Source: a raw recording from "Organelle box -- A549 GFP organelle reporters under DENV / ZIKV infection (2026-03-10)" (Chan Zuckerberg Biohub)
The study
Live A549 human lung adenocarcinoma cells, each well carrying one GFP-tagged organelle marker (NPM1, H2BC21, ACTB, SLC3A2 or G3BP1), were imaged in 3D every 6 h on a spinning-disk confocal, in two uninfected wells, one Dengue-infected and one Zika-infected well. For NPM1 there are 32 uninfected, 8 Dengue and 16 Zika fields.

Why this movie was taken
It is one uninfected control field (well B1) of a systematic collection, not chosen for what it shows; it may be uneventful. Left: GFP-tagged NPM1, a nucleolus marker, as the archive's maximum projection, which may not span the cells' whole depth; reduced in size, gamma 0.7, brightest parts can saturate. Right: the same field in label-free phase, one plane, reconstructed from brightfield. 0.353 µm per pixel. Four frames only, at 0, 6, 12 and 18 h after the first frame; cells can move, divide or detach unseen between them. Contrast is fixed across the movies with this marker; no correction for bleaching, drift or focus was added. Fields of one well may overlap and are not independent replicates.

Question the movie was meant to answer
Without virus, what do the NPM1 signal and the cells' number, shape and position look like over 18 h, and does anything change, as a baseline for the infected wells?

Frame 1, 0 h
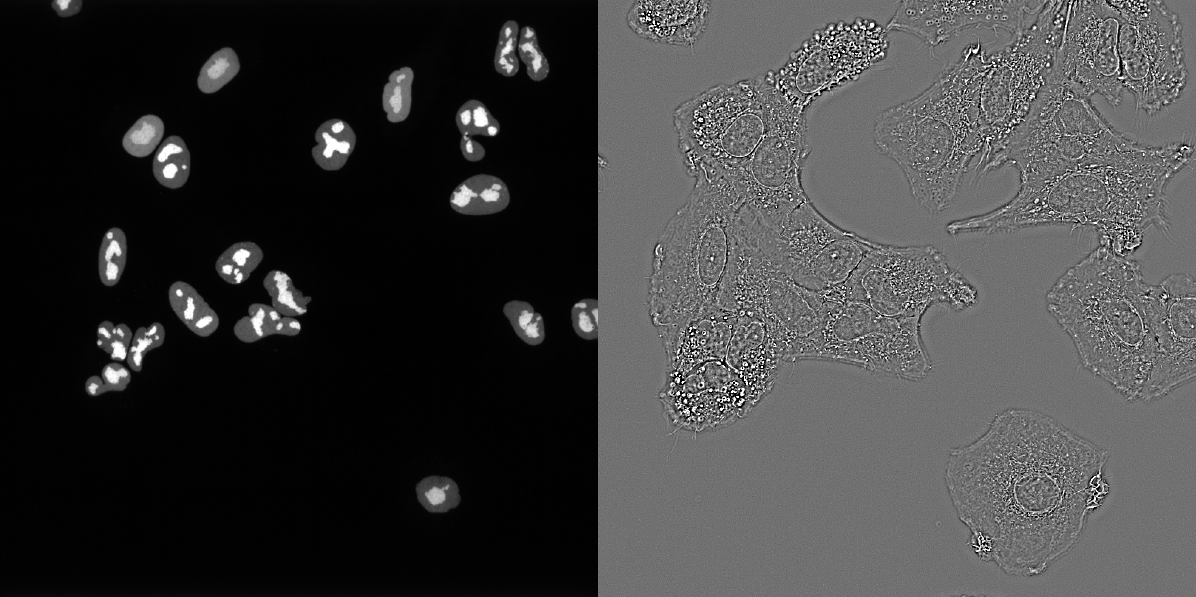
These are A549 lung adenocarcinoma cells growing as epithelial islands with bare substrate between them, plus one broadly spread solitary cell. GFP-NPM1 reports the nucleolus, where ribosomal RNA is transcribed and assembled into ribosomal subunits. From other work, NPM1 concentrates in the outer granular component, a liquid-like condensate held together by binding rRNA and ribosomal proteins [PMC4786410], and exchanges with a nucleoplasmic pool. Its distribution therefore responds to rRNA synthesis and stress. This well asks how much it varies without virus.

At 0 h about twenty nuclei are visible, all apparently in interphase: each keeps a bounded nucleus with NPM1-rich nucleoli, and none shows the cell-wide dispersal expected in mitosis. Most hold one to several irregular, partly merged nucleoli at least about five times brighter than the nucleoplasm, consistent with active ribosome production. Three nuclei, two at the upper left and one in the right-hand island, have dimmer nucleoli and a brighter nucleoplasm, a contrast of only 2 to 2.5. Partial NPM1 release, lower rRNA synthesis or differing reporter expression could explain this. One belongs to a compact, granule-rich cell, another to a flatter island cell. The solitary cell is simply dimmer throughout; its contrast is ordinary.

Several nuclei are lobed or pinched, so nuclear irregularity exists here without infection. Those in the crowded lower-left cluster are also small, about 120-130 µm² against about 200 µm² for many smooth nuclei, so some may be recent daughters.

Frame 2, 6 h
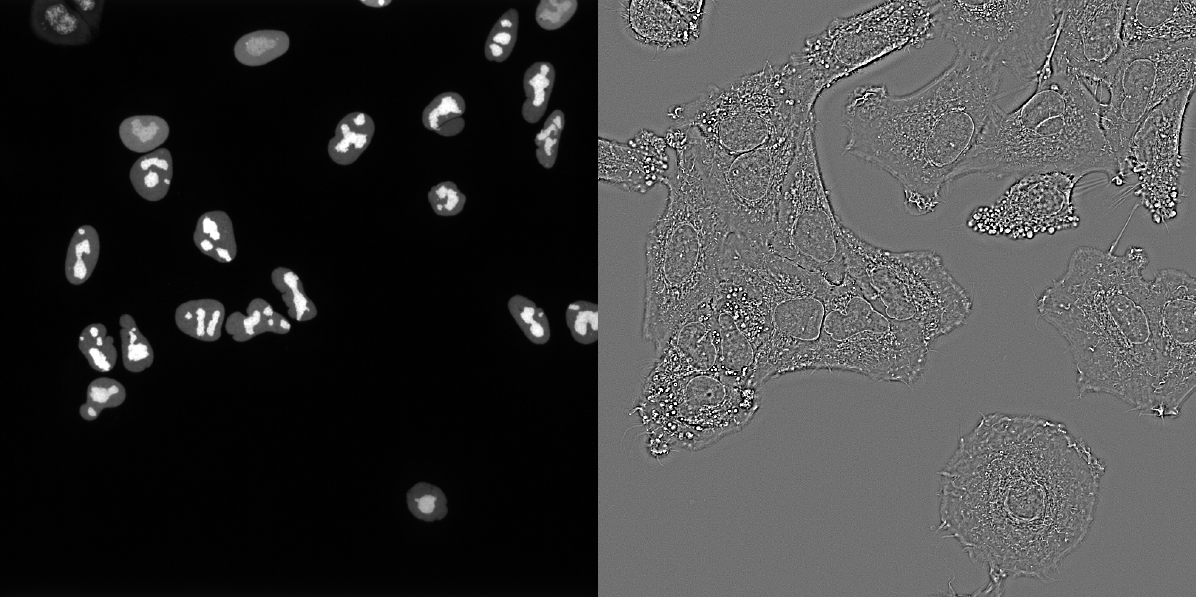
Over 6 h most cells stay in interphase and keep their nucleolar organisation while the islands rearrange. In the main island one nucleus keeps its three nucleoli despite turning and rounding, and in the right-hand island another keeps its branched nucleolus plus a separate body, so nucleoli move with the nucleus and are not rebuilt. Two of the lobed nuclei in the main island have kept their lobes. In the lower-left cluster the adjacent pair has grown from about 125 to 160 µm² each and become smoother, as young nuclei expanding in G1 might.

The weakly enriched nuclei at the upper left persist. That favours stable differences in expression or cell state over a brief stress response; the compact cell has elongated, without signs of decline. The solitary cell also keeps its single nucleolus.

At the upper-left edge, where one nucleus was visible at 0 h, two cells now lie side by side with a boundary between them in phase. Each has faint cytoplasmic NPM1 around a grainy patch. They are probably sisters leaving mitosis, when, from other work, NPM1 that coated the chromosomes returns to re-forming nucleoli [PMC4032110], but the field edge cuts them off.

The right-hand island has opened up, leaving a compact, blebby or granule-rich cell at its margin that still has bright nucleoli. Several nuclei there cannot be matched confidently across the gap.

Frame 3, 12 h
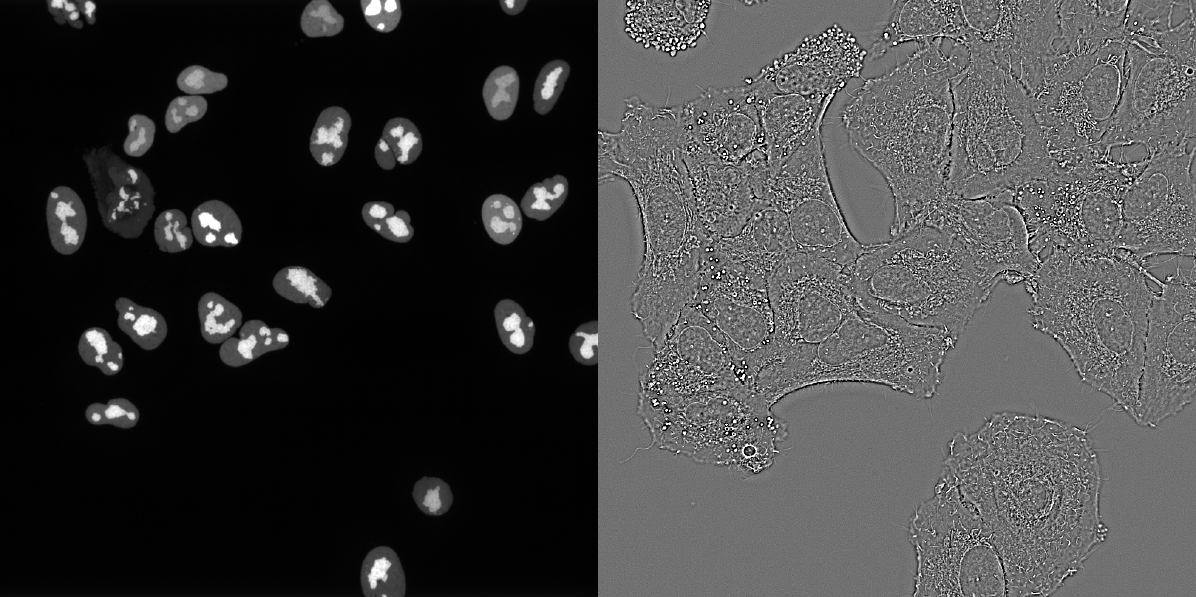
The islands grow and merge over this interval: about 28 nuclei are visible, against 24 at 6 h, and cells now bridge the gap between the main and right-hand islands. Entry contributes, since the solitary cell has a neighbour at the lower field edge. Division probably does too: two small, weakly enriched nuclei (about 130-140 µm²) lie near one another where one larger weak nucleus (about 190 µm²) lay, as if daughters inherited that state. The unseen interval leaves this unproven.

Most nuclei keep bright, irregular nucleoli, and the lower-left pair has enlarged again, to about 185-210 µm². A cleft nucleus in the right-hand island has probably persisted, now with NPM1 in its smaller lobe.

One main-island cell now has faint NPM1 throughout its cytoplasm, coarse nucleolar fragments, and no clear nuclear outline in phase where its neighbours have one. Early mitosis could explain this, with the envelope open and nucleoli coming apart before the cell rounds. Mitotic exit fits less well: the sister pair seen at 6 h had finer, grainier NPM1 in both cells, and here no neighbour shares the pattern. Interphase nuclear-envelope rupture, known to mix nuclear and cytoplasmic proteins transiently [PMC4962089], is another possibility.

At the upper-left edge, NPM1 is again concentrated in bright bodies inside lobed nuclei, which fits completed mitotic exit if these are the same cells; they are still compact and blebby.

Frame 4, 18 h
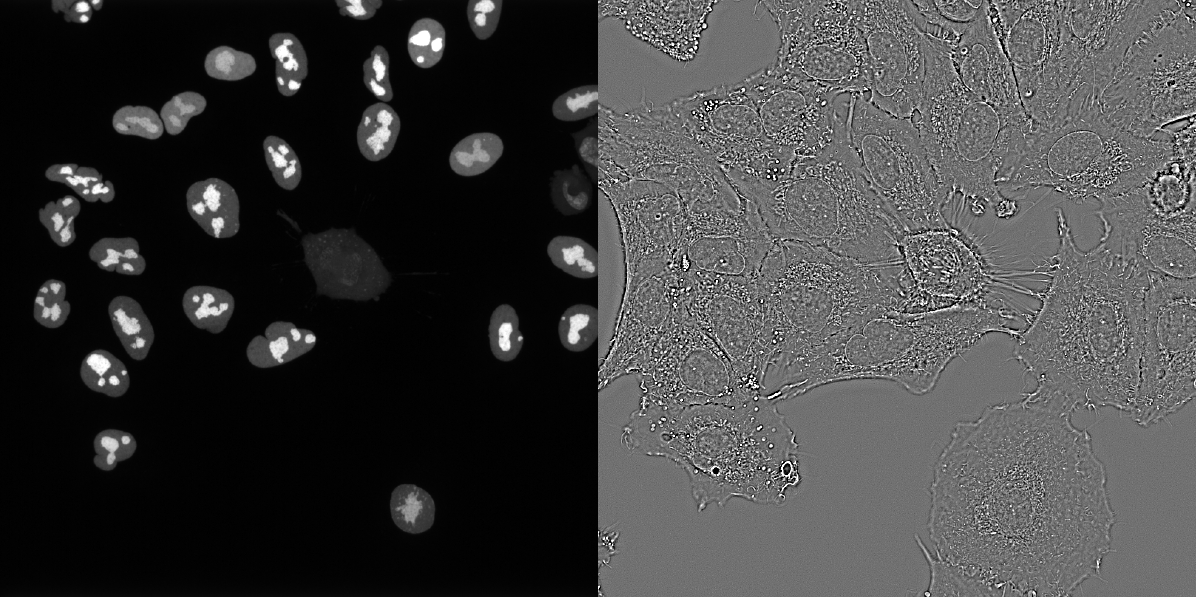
Cells are passing through mitosis, the clearest cell-cycle change so far. One cell between the islands has no nucleoli: its NPM1 is spread faintly through the whole cell, with slightly brighter grainy patches near the centre, and long fibres still tie its contracted body to neighbours and substrate. Probably it is in mitosis: in other work, CDK1-cyclin B helps shut off rRNA synthesis [PMC4449194], nucleolar proteins including NPM1 disperse and coat the chromosomes [PMC4032110], and rounding leaves retraction fibres [PMC9106588]. No chromosome plate is resolved, so the exact stage is uncertain.

At the right edge, two adjacent cells have faint cytoplasmic NPM1 and a grainier nuclear patch, one crescent-shaped. They look like sisters in mitotic exit re-importing NPM1. One is rounded, dense and refractile, as dividing cells are in other uninfected fields, though the edge cuts its neighbour off and dying is not excluded.

No cell near the 12 h cytoplasmic-NPM1 cell has that pattern now. Two adjacent lobed nuclei with bright nucleoli lie near its place. They could be its daughters, since daughters are lobed 6 h after a division in another uninfected field, but entry from the nearby edge or a repaired rupture remains possible.

The weak pair persists, as does the solitary cell, now more broadly spread, with a nucleus about half larger in outline than at 12 h. Most other nuclei keep bright, irregular nucleoli. This uninfected baseline therefore includes dispersed NPM1 and cell contraction, which alone cannot indicate infection.

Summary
NPM1 marks the nucleolus, where ribosomal subunits are assembled; in other work it binds rRNA in the granular component [PMC4786410] and disperses in mitosis, partly onto the chromosome surface [PMC4032110]. These A549 cells mostly stayed in interphase with bright, irregular nucleoli, while islands open at 0 and 6 h merged by 12-18 h. Visible nuclei rose from about 20 (0 h) to 24 (6 h), 28 (12 h) and about 30 (18 h), through entry and probably division.

NPM1 left its usual place in a few cells. At 6 h two adjacent cells at the upper-left edge had faint cytoplasmic signal around grainy patches, probably sisters in mitotic exit. At 12 h one main-island cell had cytoplasmic NPM1 and coarse nucleolar fragments, from early mitosis, less likely mitotic exit, or nuclear-envelope rupture; two lobed nuclei near its place at 18 h could be daughters. At 18 h a contracted cell held by long fibres had lost its nucleoli, probably in mitosis. The right-edge pair is probably exiting mitosis; one cell is dense and refractile in phase, as dividing control cells are, but dying remains possible.

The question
This movie answers it partly. All four frames show that NPM1-rich nucleoli are the normal state without virus, alongside weakly enriched nuclei, so nucleolar contrast varies between cells. Cell number in view rises, islands spread and join, and lobed nuclei are already present at 0 h. Cytoplasmic or cell-wide NPM1 appears in one to three cells at 6, 12 and 18 h. Two of three other uninfected fields checked show it too, up to four cells in one frame, mostly as mitotic cells or sister pairs, so infected wells must exceed that. No field-wide loss of NPM1 or of cells occurs.

The movie cannot give division or death rates: 6 h gaps hide events, cells cross the edges, and this is one field. It contains no infected cells for comparison.

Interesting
1. Weak nucleolar enrichment may be inherited. Nucleolar contrast falls into two groups: 2 to 2.5 in weak nuclei, about 5 or more in most others. Two upper-left nuclei are weak at 0 and 6 h and three at 12 and 18 h, including a small pair at 12 h; the right-hand island has others. In two other uninfected fields a third to half of nuclei are weak, so it is no sign of infection. It could reflect lower rRNA synthesis, altered NPM1 binding or heritable reporter expression. Persistence is fairly sure, inheritance is not. Test by frequent-interval lineage tracking, then 5-ethynyluridine labelling and NPM1 antibody staining.

2. The broadly spread cell keeps one main nucleolus throughout and shows no division, but its nucleus enlarges in outline from about 145 to 220 µm² between 12 and 18 h while its nucleolus becomes spiky. It might be growing through the cell cycle, simply flattening, or senescent; this is a guess from one cell. Test with EdU, p21 and senescence-associated β-galactosidase.

3. Small, lobed nuclei may mark recent division. The adjacent lower-left pair grew from about 125 to 205-230 µm² and smoothed over 18 h, and in another uninfected field a dividing cell was followed 6 h later by two lobed nuclei. Some compact, blebby cells may likewise be daughters not yet re-spread: the upper-left pair stayed compact after its probable exit, while the compact island cell flattened. Spreading alone might also smooth nuclei. Confidence is moderate for the growth, low for the cause. Test with faster imaging, a cell-cycle reporter, lamin and lipid-droplet labels, and micropatterns that control spreading.

